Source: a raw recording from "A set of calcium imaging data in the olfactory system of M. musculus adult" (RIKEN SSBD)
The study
The authors use in vivo two-photon GCaMP imaging in adult mice to record sensory neuron cell bodies, their axon terminals in glomeruli, and mitral/tufted (M/T) cell dendrites and cell bodies, comparing activity during nasal airflow and during odors.

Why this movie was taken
It is one of a series of short scans of the dorsal olfactory bulb in an anesthetized mouse, showing M/T cell dendrites in glomeruli with GCaMP3 (brighter when calcium rises). No odor is listed and sniff times are unknown; no breathing trace is supplied. Both panels show the same 509 x 56 µm strip, 0.66 µm per pixel. Top: fluorescence, gray, lightly smoothed. Bottom: dF/F against the whole-movie mean, 5 µm blur: black no change, red +12%, yellow +32%, white +60% or more, blue -10%, cyan -20%. There are 120 frames, 0.061 s apart, 0.0 to 7.3 s. There is no motion or bleaching correction and the detector offset is not subtracted, so colors are relative to this movie's own average, not to a resting baseline. No glomerulus or cell is labeled.

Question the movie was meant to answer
Without a listed odor, does M/T dendrite fluorescence change over time, where in the strip, and with any regular timing?

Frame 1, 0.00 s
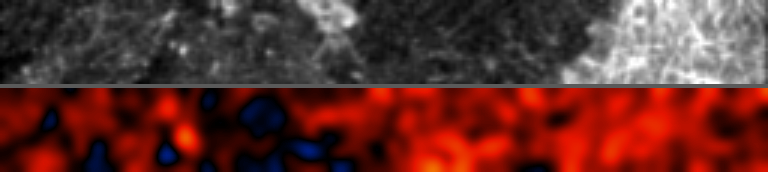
Mitral and tufted (M/T) cells, the output neurons of the olfactory bulb, are filmed here through GCaMP3 in their dendrites. Each normally sends one apical dendrite into a single glomerulus, where its tuft receives glutamate from sensory axons sharing one odorant receptor, while periglomerular and other interneurons shape the response. Synaptic excitation and back-propagating spikes let calcium into the tuft. In other work, sensory neurons also respond to the mechanical force of nasal airflow, so some glomeruli can follow breathing without odor. This scan asks whether such activity appears here, where, and with what timing.

The broad, finely textured bright area at one end, over 100 µm across, is probably the dendritic tuft neuropil of a well-labeled glomerulus. Separated from it by dimmer neuropil with sparse thin processes, a smaller bright structure with branches may be a tufted cell body or the edge of another tuft.

Fluorescence starts modestly above the movie average, about 8% across the large tuft and the neighboring dim neuropil, and is patchy near the smaller structure. The dendrites could be carrying calcium from a recent inhalation or spontaneous firing, but early bleaching would also raise this first frame, so one frame cannot establish activity or rhythm.

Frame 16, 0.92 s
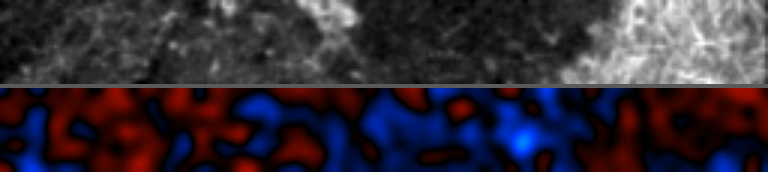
M/T dendrites in two separate places brighten and dim together: the large tuft, and a zone about 100 µm wide near the opposite end of the strip. Both peak at 0.37 s (about +10% in the tuft, +8% in the far zone) and again at 0.74 s (+9% and +12%). Between, they sag to near average at 0.55 s, and they are back there by 0.92 s. Bleaching cannot produce these returns. The 0.37 s spacing, about 2.7 per second, lies within the 2–4 Hz at which anesthetized rodents breathe [PMC7378796], so airflow-driven sensory input could be pacing the dendrites. Two cycles only suggest a rhythm.

The tissue between hardly takes part. The dim neuropil beside the tuft stays near or below average at 0.74 s, and the zone beside the branched structure gains at most a few percent, so laser flicker shared by the strip cannot explain the lifts. Their fall within about 0.2–0.3 s does not exclude calcium, because GCaMP3 releases calcium with a half-time near 0.13 s at body temperature [PMC4630588]. Breathing could also tilt or shift the tissue in depth and imitate the rhythm.

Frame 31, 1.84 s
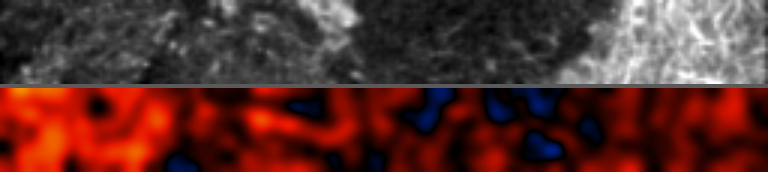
The far zone's M/T dendrites and the large tuft keep beating together, with three more lifts at about 1.17, 1.5 and 1.84 s. The far zone averages about +7, +9 and +11% at these peaks and falls to about -3% at 1.04 and 1.35 s and to average at 1.66 s. The tuft follows with peaks near +4–6%. Successive peaks are 0.3–0.4 s apart, as before, so this is now a repeating rhythm rather than random flicker. Its rate fits breathing under anesthesia, with airflow-driven sensory input the likely neural cause and breathing movement the main alternative.

The zone between the far zone and the branched structure behaves differently. It ignores the 1.17 s lift and gains only a few percent at 1.5 s, but then rises to about +6%, with patches near +11%, at 1.78 s, when the far zone and tuft are only 2–3% above average. This looks like a small local calcium rise in another set of dendrites, although a local depth shift could imitate it. The dim neuropil beside the tuft shares the 1.17 s lift (+6%) more than the later ones.

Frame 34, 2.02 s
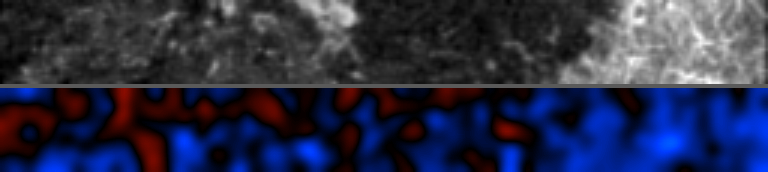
The M/T dendrites of the far zone and the large tuft are in the falling phase of their shared beat. The far zone eases from about +11% at 1.84 s to +9, +6 and average by 2.02 s, while the tuft goes from +4% to about -5%. Losing half of the far zone's lift in roughly 0.1 s is fast but not impossible for GCaMP3, whose calcium-free brightness is unknown here. The last step, some 6 percentage points in one frame, appears in the far zone, the tuft and the branched structure together, so movement or an excitation change may add to it.

The far zone covers about 100 µm and ends near an oblique dark gap in the tissue. That width and edge suggest a separate, faintly labeled glomerulus, though this is a guess. Beyond its outer side, the extreme end of the strip was also raised by about 13% at 1.84 s and has lost it.

The neighboring zone across the gap sinks from +5% to about -1% over the same frames, so its small rise lasted only about 0.3 s.

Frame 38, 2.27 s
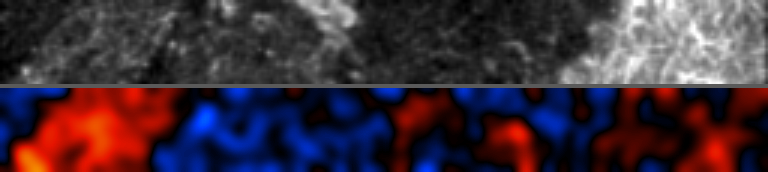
The far zone's M/T dendrites start their next beat. The zone bottoms at about -4% at 2.09 s and climbs through -1 and +4% to about +9% at 2.27 s, with patches near +14%. The neuropil just across the oblique gap sinks slightly, to about -3%, so an excitation change shared by the whole strip cannot explain the rise. The upstroke lasts about 0.2 s, plausible for GCaMP3, and its sharp end at the gap strengthens the guess that this is a separate glomerulus whose tufts share sensory input. A depth shift bringing more labeled neuropil into focus could still mimic it.

The large tuft recovers at the same time, from about -5% to +2%, a smaller excursion on the same schedule. The trough comes about 0.4 s after the previous one, so the far zone keeps the rhythm it shares with the tuft rather than starting an isolated episode.

A small patch around a thin process beside the tuft also brightens, to about +9% at 2.21 s, and is a little lower at 2.27 s; calcium in that neurite or a slight refocus could produce it.

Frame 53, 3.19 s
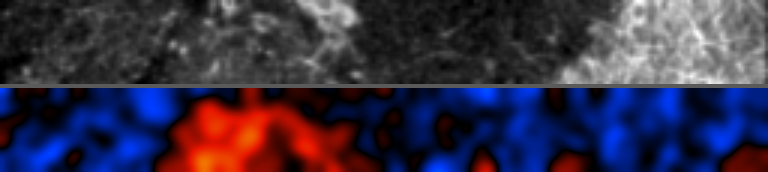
M/T dendrites now show two kinds of behavior. The far zone and large tuft continue their joint beat. The far zone peaks at 2.33 s (+11%), dips to +2% at 2.45 s, peaks again near 2.6 s (+9%), falls to -6% at 2.88 s, and reaches only +3% at 3.07 s. The tuft peaks at 2.27, 2.58 and 3.01 s. What looks like a half-second elevation in the far zone is therefore two beats on a raised level.

The zone between the oblique gap and the branched structure then makes a larger, slower rise of its own. It goes from about -2% at 2.88 s to +4% at 3.01 s and +9–10% at 3.13–3.19 s, with patches near +16%, while the far zone and tuft fall below average. Opposite changes rule out shared excitation. The rise spans roughly 0.2–0.25 s and fits synaptic drive or spiking across the tufts of a second glomerulus, though a local depth shift remains possible. The far zone's beat at 3.07 s reaches a lower peak than its two predecessors. The zones could be inhibiting one another through interneurons, but one coincidence is weak evidence.

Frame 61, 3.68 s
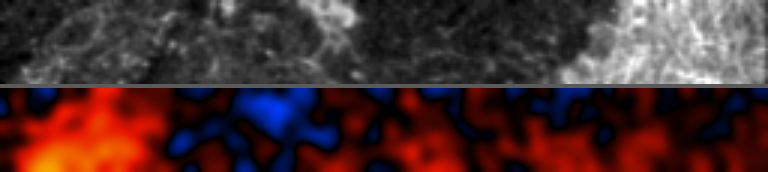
The M/T dendrites beside the branched structure quiet down, and the far zone then makes its strongest upstroke so far. The first zone eases from about +9% at 3.19 s to +6% at 3.31 s, +3% at 3.44 s and average by 3.50 s. That decline, halving in about 0.2 s, suits calcium leaving GCaMP3 as firing or synaptic drive wanes.

The far zone's intervening beat is almost absent. It stays near average at 3.31–3.44 s, although the tuft still peaks at 3.37 s (+3%). The zone then falls to -5% at 3.56 s and jumps from average at 3.62 s to +12% at 3.68 s, with patches near +19%. The dim neuropil beside the tuft lifts by about 6 points in that frame and the tuft by about 2, while the neighboring zone does not change. Most of the jump is therefore local and stops at the oblique gap. Its fine processes gain contrast in proportion to the zone's overall brightness, which calcium in the same dendrites would produce without refocusing.

The upstroke falls about one beat after the tuft's 3.37 s peak, so its timing follows the shared rhythm; its size is what stands out.

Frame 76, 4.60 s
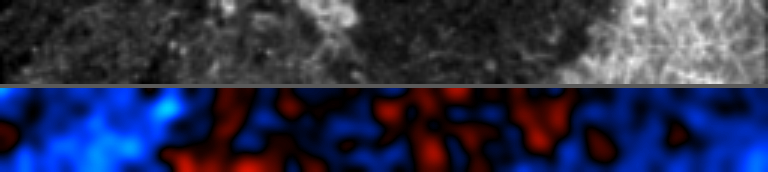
The far zone's M/T dendrites finish their strongest beat and then enter a low in which the rhythm is much weaker. The zone peaks at +14% at 3.74 s, is +11% at 3.80 s, and has fallen to about -5% by 3.99 s. It then stays about 4–10% below average, with ripples of only about 2–6 points, peaking near 4.15 and 4.48 s. Excursions had commonly been 10 points or more. The fall over about 0.25 s is steep for GCaMP3, so movement may contribute, but the fine processes lose contrast only in proportion to the zone's brightness.

The large tuft keeps its beat through this low, with peaks at 3.74, 4.11 and 4.42 s and swings of about 5–8 points. The pacing source has therefore not stopped. The far zone's dendrites probably receive less excitation or more inhibition for a few cycles, though slow drift in focus could also reduce them.

The neighboring zone does not light up as the far zone dims. It sinks to about -5% between 4.17 and 4.42 s and returns only to average by 4.60 s.

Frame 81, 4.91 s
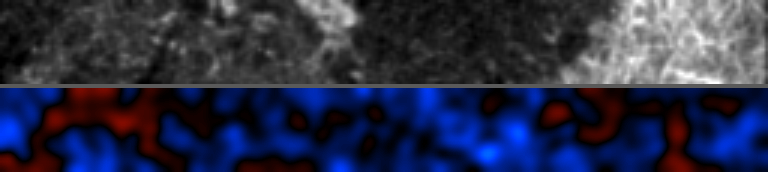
The far zone's M/T dendrites regain a clear beat. Their neuropil goes from about -10% at 4.66 s to -2% at 4.78 s and +2% at 4.85 s, with patches near +6%, before slipping back to average at 4.91 s. The large tuft rises and turns over with it, from -7% at 4.66 s to average at 4.85 s, while the neuropil across the oblique gap stays within about 2% of average. The rise is thus shared by two separated places and skips the tissue between, as expected if both glomeruli receive input paced by breathing. Breathing movement that affects the two places differently remains possible.

The far zone's swing of about 12 points matches its earlier beats, so the preceding low did not abolish the rhythm. The peak falls about 0.37 s after the small ripple at 4.48 s. Because the movie mean includes the bright peaks, values somewhat below average may be close to this zone's resting level rather than active suppression.

The neighboring zone shows no response of its own here.

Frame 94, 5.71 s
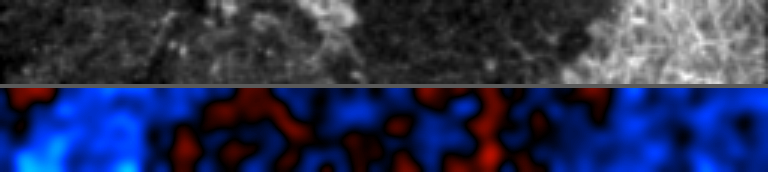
The far zone and large tuft complete two more beats. The far zone's M/T dendrites fall to about -6% at 5.03 s, rise to +7% at 5.21 s with patches near +10%, drop to -3% at 5.40 s, make a small peak of about +1% at 5.52 s, and sink to -8% by 5.71 s. The tuft peaks at the same times, near average and +1%, with troughs at 5.03, 5.34 and 5.64 s. Together with the 4.85 s peak, the spacing is again 0.3–0.4 s. The 5.21 s lift largely stops at the oblique gap and is therefore partly local, but its timing belongs to the shared beat.

The far zone's beats vary in strength while the tuft's stay more even, so the two sets of dendrites seem to receive a common timing signal with different gain. Breathing through sensory input would do this, as would breathing movement acting on differently labeled tissue.

The neighboring zone stays about 3–4% below average from 5.34 to 5.64 s and returns to average at 5.71 s, with no beat. The dim neuropil beside the tuft rises from -5% at 5.03 s to about +4% at 5.46 s and loses it by 5.58 s, close to the second beat.

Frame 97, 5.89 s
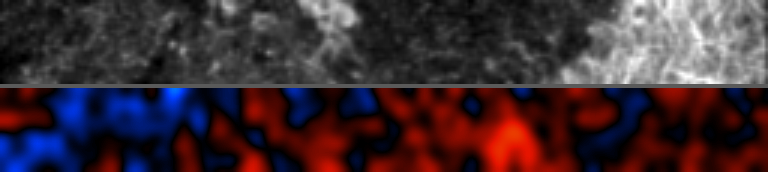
The far zone's M/T dendrites and the large tuft rise together again in the upstroke of a beat. The far zone goes from about -10% at 5.77 s to -2% at 5.89 s, and the tuft from -5% at 5.71 s to slightly above average. Common timing does not argue against neural activity here, because sensory input locked to breathing would excite several glomeruli in the same phase. Breathing movement could produce the same lift. The far zone still ends lower than its surroundings, on a depressed level like that of its earlier low.

The neighboring zone averages only about +1%, with patches near +5%, and shows no beat.

A small patch around thin processes beside the tuft does something separate. It goes from average at 5.71 s to +6% at 5.77 s, while the tuft is still low, and reaches about +11% at 5.89 s. Calcium entering those neurites is a reasonable reading, since the surrounding dim neuropil gains less, but a small refocus of thin processes could also produce it.

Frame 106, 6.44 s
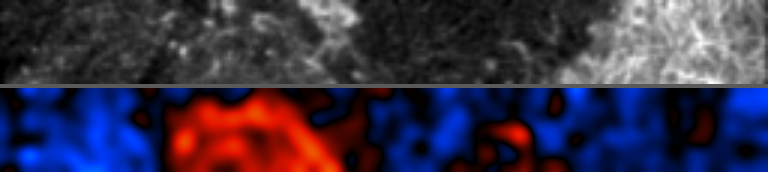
The M/T dendrites between the oblique gap and the branched structure make another slow rise of their own. Their zone averages only +1–3% through 6.32 s, then reaches +7% at 6.38 s and +9% at 6.44 s, with patches near +13%, while the far zone and large tuft fall to about -6% and -2%. Shared excitation cannot explain opposite changes. The rounded edge of the brightening resembles one glomerulus whose tufts share synaptic drive, though a local depth shift is not excluded. It comes about 3.4 s after this zone's previous clear onset.

The far zone keeps the beat it shares with the tuft. It falls to about -11% at 6.13 s, climbs 12 points to +1% at 6.32 s and falls again; the tuft peaks at 5.95 and 6.26 s. The slow rise is thus independent of the beat's usual course.

Two small places stay raised longer. The thin-process patch beside the large tuft holds about +6–11% from 5.77 to 6.26 s before easing, and a spot near the foot of the branched structure is up by about 5–14% from 5.89 s. Such sustained lifts suit calcium better than the beat does, although refocusing remains possible.

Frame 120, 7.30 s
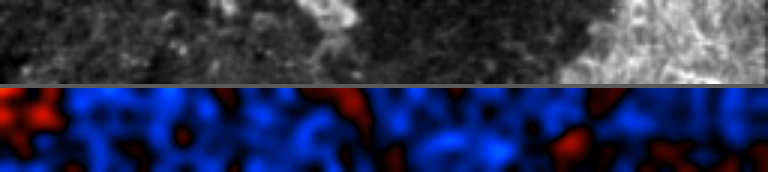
The M/T dendrites beside the branched structure quiet down, completing the episode that peaked near 6.44 s. Their zone eases from about +9% to +6% at 6.56 s, +3% at 6.69 s and average by 6.75–6.81 s, halving in about 0.2 s as calcium leaves GCaMP3 and drive wanes.

The far zone and large tuft keep beating. The far zone rises from -8% at 6.50 s to +5% at 6.63 s, falls to -8% at 6.87 s, returns to average at 7.05–7.12 s and is down again at 7.24 s. The tuft peaks at 6.63 and 7.05 s. The tuft has now made 19 beats, on average 0.37 s apart (2.7 per second), within the breathing range of anesthetized rodents. This movie carries no breathing trace, so the match in rate supports airflow pacing without proving it.

The thin-process patch beside the tuft shares a last lift near 6.6 s (+8%) and fades by 6.87 s. The extreme end of the strip is raised by about 5% at 7.12–7.30 s; calcium entry or tissue sliding into view could explain it.

Overall, two glomerulus-like areas share a regular beat, the zone between them makes slower separate rises, and the widespread late low may include bleaching.

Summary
Mitral and tufted cells gather sensory input through dendritic tufts in glomeruli, where synaptic drive and back-propagating spikes raise calcium and brighten GCaMP3. Here the large, strongly labeled tuft and a faint zone near the opposite end, probably two separate glomeruli, beat together throughout the movie without a listed odor. Peaks recur on average every 0.37 s, about 2.7 per second. Typical trough-to-peak swings are 4–9 percentage points in the tuft and mostly 5–15 in the far zone, largest at 3.74 s and weakest near 3.35 and 4.15 s. The zone between the oblique gap and the branched structure does not follow this beat. It makes slower rises that peak at 1.78 s (+6%), 3.13 s (+10%) and 6.44 s (+9%). A patch of thin processes beside the tuft is raised for nearly a second from 5.77 s. The beat falls within the 2–4 Hz breathing of anesthetized rodents [PMC7378796], and GCaMP3, with a calcium-release half-time near 0.13 s at body temperature [PMC4630588], can follow it, damped. Bleaching may contribute to the high start and low end.

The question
Yes for change, place and rhythm; the cause stays open. Fluorescence changes in local areas. Regular 0.37 s timing holds from the first second (0.37 and 0.74 s) to the last (6.63 and 7.05 s) in the large tuft and the far zone, weakly in the dim neuropil beside the tuft, and not detectably in the neighboring zone. Laser flicker shared by the strip therefore cannot explain it. A second strip in the series has a similar rhythm, near 2.9 per second, also confined to one end. Breathing is the likely pacemaker, through airflow-driven sensory input, tissue movement or both. The tissue does shift sideways with the beat by about 0.2 µm, but the neighboring zone shifts equally without brightening. Depth movement cannot be measured and no breathing trace exists, so neural coupling to airflow is supported, not proven.

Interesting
1. Neighboring dendritic zones behave differently: one follows the beat, the other shows only slow, separate rises. Glomeruli may differ in airflow sensitivity; in other work about a tenth of superficial tufted cells and no mitral cells were excited by inhaling clean air [PMC6597857]. The difference is clear, its cause not. Imaging sensory terminals in both zones during controlled airflow would test it.

2. The far zone's beat lags the tuft's by about 20–25 ms, less than one frame but consistent across most cycles. Glomeruli could respond at different breathing phases, or movement could reach them differently. Confidence is low to moderate; faster scanning with a breathing trace and a calcium-insensitive second label would decide.

3. The far zone's beat varies in strength while the tuft's stays steadier. It nearly vanishes near 3.35 s as the neighboring zone is active, but stays strong at 6.32 and 6.63 s around that zone's next rise, so mutual inhibition is not consistently supported. Changing interneuron inhibition or slow focus drift could set the gain; longer recordings with inhibition blocked would separate them.

